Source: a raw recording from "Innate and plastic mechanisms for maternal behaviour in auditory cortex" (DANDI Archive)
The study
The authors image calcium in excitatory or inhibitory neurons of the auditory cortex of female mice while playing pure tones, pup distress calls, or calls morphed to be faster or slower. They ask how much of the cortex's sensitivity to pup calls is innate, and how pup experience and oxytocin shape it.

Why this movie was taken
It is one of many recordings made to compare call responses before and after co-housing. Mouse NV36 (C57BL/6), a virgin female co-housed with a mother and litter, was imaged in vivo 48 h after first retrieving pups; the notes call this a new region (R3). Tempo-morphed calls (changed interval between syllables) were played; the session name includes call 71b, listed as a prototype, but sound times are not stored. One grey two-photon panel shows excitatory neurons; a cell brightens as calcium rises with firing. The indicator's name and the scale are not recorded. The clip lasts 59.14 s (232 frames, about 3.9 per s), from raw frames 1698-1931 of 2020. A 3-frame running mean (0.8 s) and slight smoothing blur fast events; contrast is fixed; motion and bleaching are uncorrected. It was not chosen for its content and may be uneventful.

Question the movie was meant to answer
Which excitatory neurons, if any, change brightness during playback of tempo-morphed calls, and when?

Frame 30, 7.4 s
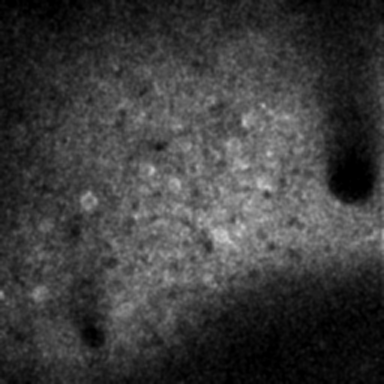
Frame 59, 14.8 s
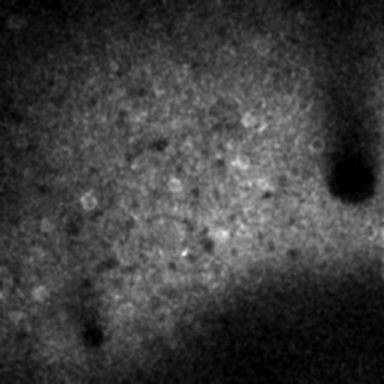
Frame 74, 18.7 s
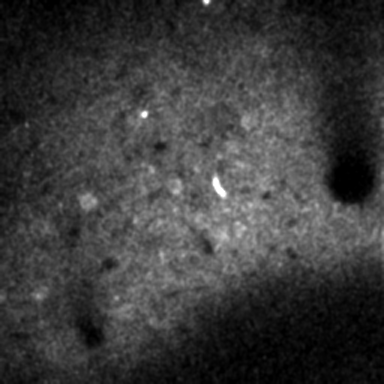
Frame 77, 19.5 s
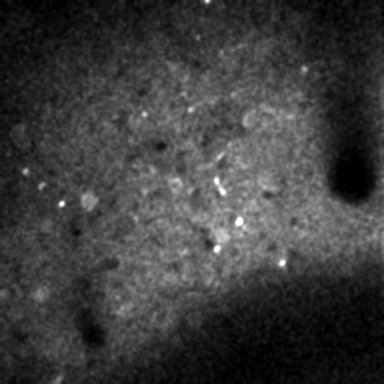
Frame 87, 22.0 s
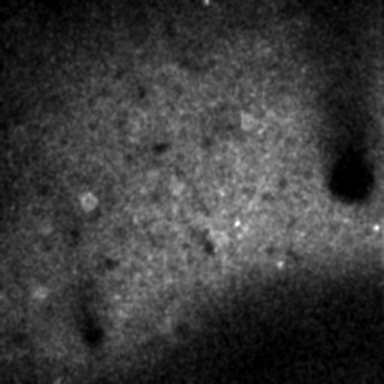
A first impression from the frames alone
One excitatory neuron bursts once per roughly 10.2 s cycle while most of the field stays quiet. The frames and notes show six bursts peaking at 6.4, 17.6, 26.5, 37.2, 47.2 and 57.6 s, with no clear event between them. The summary reports the same cycle step in a companion recording of this field. A timed session event, most simply playback, is the best inference. What stands out is reliability in a single cell: it answers every cycle even though the calls are tempo-morphed, so it may tolerate changes in syllable timing. A response to arousal or movement evoked by the sound would look similar.

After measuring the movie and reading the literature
One auditory neuron fires on the trial clock
In one mouse that had learned to retrieve pups, one auditory-cortex neuron lit up on 6 of 6 ten-second cycles in one recording and clearly on 5 of 6 in a second, in step with the frame count, as expected of a cell answering timed playback, but without sound times neither the cause nor any indifference to call tempo could be tested.

What could not be tested comes first. Sound times, tempo order, silent trials and behaviour are not stored, so no measurement here can show that a pup call caused these events or that the cell ignores tempo.

What is seen is firm. One ring-shaped soma flashes on 6 of 6 cycles in 59 s and is otherwise silent; half-rise intervals average 10.22 s, with autocorrelation peaks at 40 and 80 frames. The rest of the field is not quiet: several neighbours and processes fire strongly, but unlocked.

The cycle belongs to the recording's clock. A blind pixel search found this same soma in the main movie and, more weakly, in rec_15980944, a second recording of the field. There it responds clearly on 5 of 6 trials and marginally on one. The phase taken from the main movie predicts 944 (rank 2 of 232 shifts), and the two agree at p 0.001 with the phase left free. In four movies of other fields or mice, neuropil peaks at the same raw-frame phase (pooled, corrected p 5e-5), and a small source in rec_15980872 responds on 5 of 5 tested trials. Sound playback every 40 frames is the natural reading, at about 85%.

Some measurements went against this. Neuropil in this field is not locked in either recording. Total event onsets in the main movie do not cluster at the trial phase. One event rises about 0.8-0.9 s late. A candidate source in rec_15980873 skips its first three trials and fails the shift test. In rec_15980872, and slightly in rec_15981207, image motion rises at the trial phase, so their neuropil could include movement; in the main movie and 944 it does not.

Processing cannot make the result. A 3-frame mean and slight blur widen events and shift onsets by about a frame, but cannot create a 40-frame period in one soma. The fixed contrast clips the four largest events, so amplitudes are lower bounds. The excerpt does limit it: 12 complete trials in two windows, out of 50 per file if trials are 40 frames long (inference).

Tempo tolerance is unsupported. If morphs were blocked by ten, all six main trials share one tempo; and responses in 944 range from 16 to 144 levels, which fits variability or tuning as well.

The nearest paper opened, PMC7459331, reports sparse layer 2/3 neurons that burst reliably to trained sounds; the source abstract already reports broadened excitatory responses after co-housing, and the full paper was unavailable. What remains is one clean example in one mouse and a probable trial clock. Sorting all trials by the authors' playback order would decide the tempo question.

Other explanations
Shares are estimates and sum with the lead to about 100%. 1) Sound-evoked arousal or movement, about 8%: neighbouring somata active in the same minute are unlocked and displacement does not track the signal, but there is no behavioural record; untested. 2) Another trial-timed cue, such as equipment noise, about 4%: untested. 3) Acquisition artefact at a 40-frame boundary, about 2%: no repeated frames; frame difference at the boundary matches the rest in the main movie (9.06 against 8.98) and 944 (9.39 against 9.38), and motion steps are not raised (0.38 against 0.37; 0.51 against 0.53). In 872 motion steps are somewhat raised at the boundary (0.78 against 0.54, rank 3 of 40 phases), and in 207 slightly (0.46 against 0.38, rank 6 of 40). That counts against using those two movies' neuropil as clean support, and fits either sound-evoked movement or an artefact. 4) Intrinsic slow rhythm, or chance choice of one regular cell among about 40, under 1%: the phase found in the main movie carried over to 944.

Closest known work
Nearest opened: PMC7459331: about 5% of layer 2/3 auditory neurons burst reliably, trial by trial, to a trained sound. Same: sparse, large, reliable responses of single cells. Differs: trained noise or chords with logged 50 ms sounds, random intervals, no pup calls. PMC7677212 (not readable; archive abstract only): same dataset and question, population statement. PMC11538960 (opened): two-photon responses to adult male ultrasonic syllables in young mice, with a responsiveness test credited to Schiavo 2020. PMC8387235 (opened): call responses in auditory cortex rise during co-housing, by units and photometry. PMC13321355 (opened): brain-wide mapping of pup-call responses. Left as new: only this individual example and the 40-frame phase recovered from files without sound times; no new principle.

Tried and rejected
Repeated frames: none. Motion as the cause in the main movie and 944: rejected. Other fold periods, 28-60 frames: 40 is best for this cell in both recordings. Locked neighbours: the elongated, lower, right, bottom and steady cells are not locked, though the elongated and bottom cells rise near phase on one trial each. Neuropil lock in this field with the cell masked: not found (p 0.45 and 0.39). All-source event counts by phase in the main movie show no peak at the trial phase (5 of 67 onsets in the first bin). Order-of-five: the repeated pair agrees in 944 (144, 131) but not in the main movie (66, 121); inconclusive. Post-hoc p of 5e-5 for joint phase: replaced by the corrected 0.001. Finding this cell in naive baseline 917: field displaced about 26 px with different visible somata, so no before-after comparison.

